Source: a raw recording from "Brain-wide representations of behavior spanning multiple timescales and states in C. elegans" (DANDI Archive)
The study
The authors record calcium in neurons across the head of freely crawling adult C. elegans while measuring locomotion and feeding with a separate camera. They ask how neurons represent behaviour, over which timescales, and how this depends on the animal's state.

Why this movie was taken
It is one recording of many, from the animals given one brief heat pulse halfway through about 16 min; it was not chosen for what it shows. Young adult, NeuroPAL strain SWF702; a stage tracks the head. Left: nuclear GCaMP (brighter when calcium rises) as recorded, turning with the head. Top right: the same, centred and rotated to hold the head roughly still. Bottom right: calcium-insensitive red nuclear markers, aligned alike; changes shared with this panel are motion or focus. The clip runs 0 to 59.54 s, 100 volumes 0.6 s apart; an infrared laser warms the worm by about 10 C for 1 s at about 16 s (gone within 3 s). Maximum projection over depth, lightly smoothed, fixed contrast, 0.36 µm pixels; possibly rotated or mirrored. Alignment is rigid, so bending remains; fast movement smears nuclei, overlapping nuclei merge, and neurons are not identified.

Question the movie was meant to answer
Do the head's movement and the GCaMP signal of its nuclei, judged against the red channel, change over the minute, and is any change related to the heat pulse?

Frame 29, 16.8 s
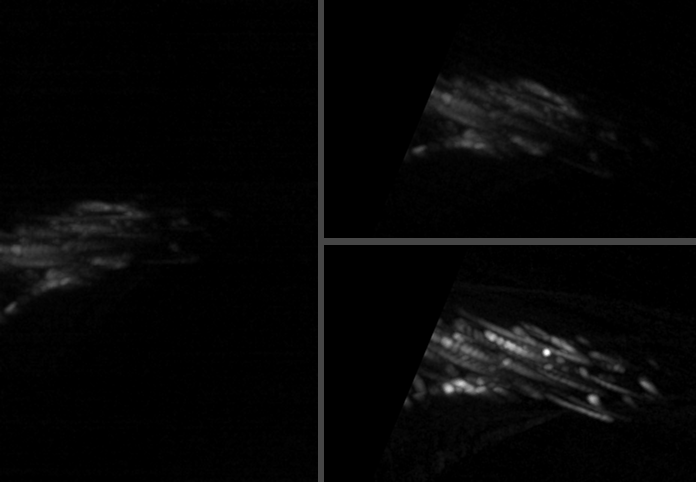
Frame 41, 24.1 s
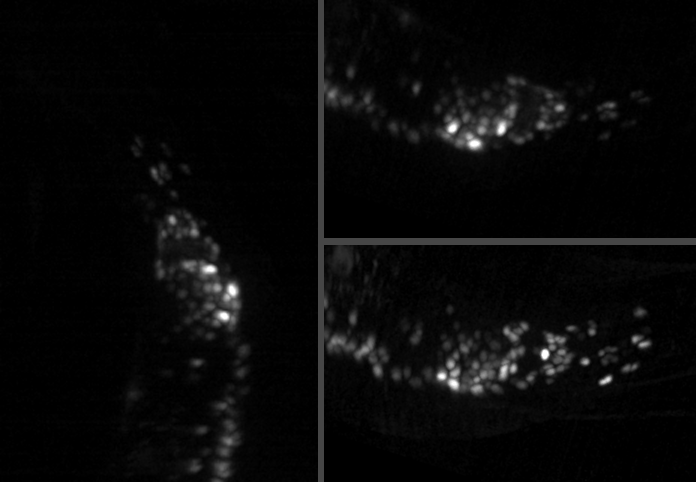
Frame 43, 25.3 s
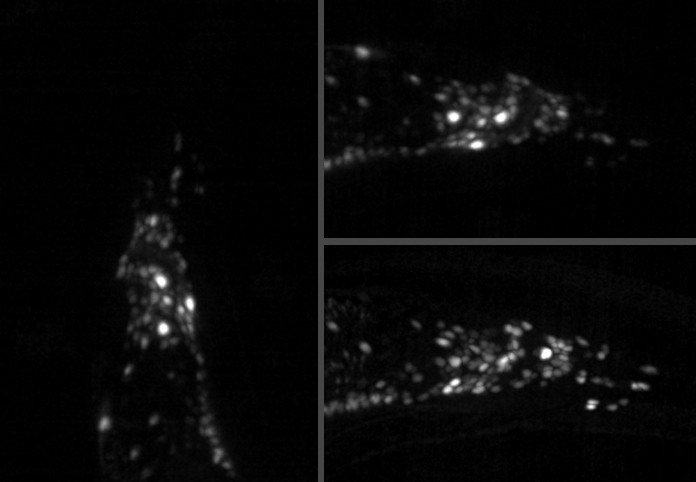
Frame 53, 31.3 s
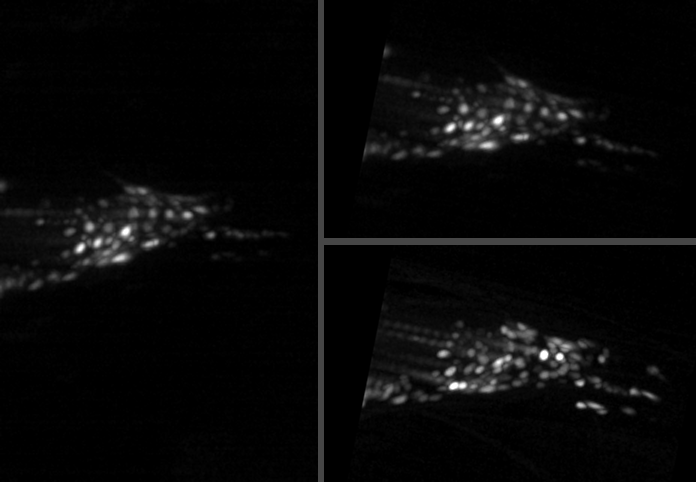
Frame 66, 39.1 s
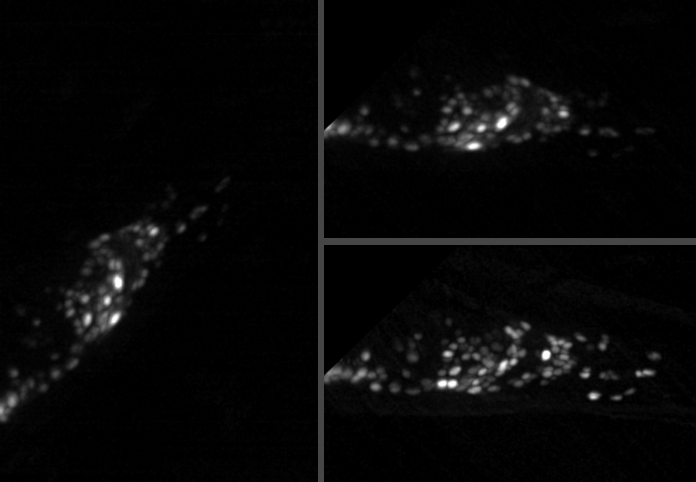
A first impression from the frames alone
A slow single transient after the pulse in a dorsal-flank cell with little red marker. Seen: the cell is prominent at 25.3-30.1 s and still visible at 33.7-35.5 s, with little red signal. Per the earlier notes it was faint at 16.2 and 19.2 s and did not rise clearly in the second long reversal. It therefore follows neither backing nor bend. Inference: it may be a slow sensory, neuromodulatory or aversive response beginning within about 9 s of heat. Its position suggests a neuron such as SDQR, BDU or ADE, but identity is open. Other pulsed worms were inconsistent, per the notes.

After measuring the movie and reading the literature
Dorsal flash also occurs without heat
A cell on the worm's back behind the brain flashes with calcium about 8 seconds after a heat pulse, but cells in the same place also flashed in both unheated worms where they could be seen and not in one heated worm, and they most resemble a known non-neuronal cell that fires with each defecation cycle.

First, what could not be tested. Cell identity, several cycles of firing, and defecation itself are all outside these one-minute, unlabelled projections, and the source paper could not be opened. The identity below is inference.

The brightening is real. A small cell on the dorsal edge, well behind the head ganglia, is faintly visible before the heat pulse (mean 74) and dim at 18-20 s (47). It is then unmeasurable until a blurred 85 at 24.1 s, and reaches 480 at 24.7 s and 551 at 25.3 s, with fine processes lit in both directions. It falls over about ten seconds with a second hump, and does not rise in the next long reversal. Red is nearly absent there while neighbouring nuclei are clear. Projection could merge cells at different depths or hide a gradual start, and the excerpt hides the event rate, but none of these would make a visible cell and its processes brighten this much while neighbours stay unchanged in red.

A heat-evoked neuronal response is not supported. Counting this movie, a matching event appears in 2 of 3 pulsed worms and in 2 of 2 unheated worms where the region could be seen; a third unheated worm was not testable. In one unheated worm the rise is caught, from 62 to 944 in one volume. Timing relative to backing is inconsistent.

The best fit is the head mesodermal cell, not a neuron. It lies dorsally above the rear pharyngeal bulb with processes fore and aft, and in freely moving adults on food spikes about every 50 s with defecation, rising 12-fold on average. Rises here are 7.5- to about 16-fold in the three movies with a baseline. Absent pan-neural red fits a non-neuron carrying leaked GCaMP, though no source for such leak was found. Several measurements go against this: decay is faster than the published 9.55 s half-time (5.8 s here, faster in places elsewhere), two movies show a second hump, one shows two adjacent bright spots, three of the four worms with events were pumping little or not at all, one worm had no event in 60 s, and neck shortening was inconclusive. I put identity at about 80% and a defecation-cycle spike at about 70%.

In both pulsed worms with an event it starts about 7-8.7 s after the pulse. A heat-reset clock would explain that, but with two animals, one exception, and an unheated event at a similar clip time, coincidence is likelier.

The nearest known paper is PMC10349088. If the identity is right the spike is already known, and the practical lesson is not to count this red-poor dorsal spot as a heat-responsive neuron.

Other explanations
1. Slow heat-evoked neuron (SDQR, BDU, ADE), about 4%. For: about 8 s after the pulse in 2 of 3 pulsed worms. Against: events in 2 of 2 testable unheated worms, none in 1 pulsed worm, almost no pan-neural red.
2. A neuron active without regard to heat, including a reversal or turn signal, about 7%. Onset or first sight relative to backing is inconsistent: about 8 s into a reversal here, 4.8 s into one in 16049392, 4-5 s after one ended (1-2 s before the next) in 16049389, 3.6 s after one ended in 16049366. Defecation is itself loosely coupled to backing.
3. Another non-neuronal cell, e.g. dorsal muscle, about 8%. Against: one discrete cell with long processes, about one event a minute; muscle was not tested directly.
4. Entry into volume, focus or motion, about 1%. Against: visible at baseline before and after, neighbours unchanged in red, processes brighten too.
hmc takes the remaining 80%. Heat resetting the clock in hmc is a sub-case, given under novel case.

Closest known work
PMC10349088 (opened, passages), nearest: hmc calcium spikes about every 50 s in freely moving adults on food. Same: large fast spike (12-fold average), slow decay, cell body and processes light up. Different: GCaMP driven by nmur-3, longer half-decay (9.55 s), no heat, not a whole-brain strain.
PMC12377808 (opened, passages): hmc anatomy matching position and processes; no calcium imaging in what was read.
PMC4657007 (opened, passages): backing coupled to the defecation cycle; no hmc imaging in what was read.
PMC13277833 (opened, passages): same strain; ADA, AVH and PVQ integrate aversive input. These are neurons; hmc not met in what was read.
PMC9120479 (abstract only): AVL and DVB spikes in defecation.
Left as possibly new: only that this pan-neuronal strain may report hmc, which is not proven here.

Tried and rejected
- Focus, field-of-view or motion artefact: rejected by pre-pulse baseline and red neighbours.
- Heat specificity: rejected by 2 of 2 testable unstimulated movies and one negative pulsed movie.
- Head shortening at onset, from red spread and nose position: inconclusive in 3 of 4 movies; only 16049392 is suggestive (nose x 315 to 297/294, cell displaced about 29 px toward the head), and bending confounds it.
- Looking for a simultaneous AVL-like neuron by difference images: registration too poor.
- Bad tracking points: f53, f54 no value (cell at frame edge), f78 mis-seeded, f40 of 16049389 mis-seeded.
- Not done: pixel saturation check; depth (only projections supplied); automated trace in 16049371.
- Source paper unreadable. One search on clock reset by heat found nothing direct.

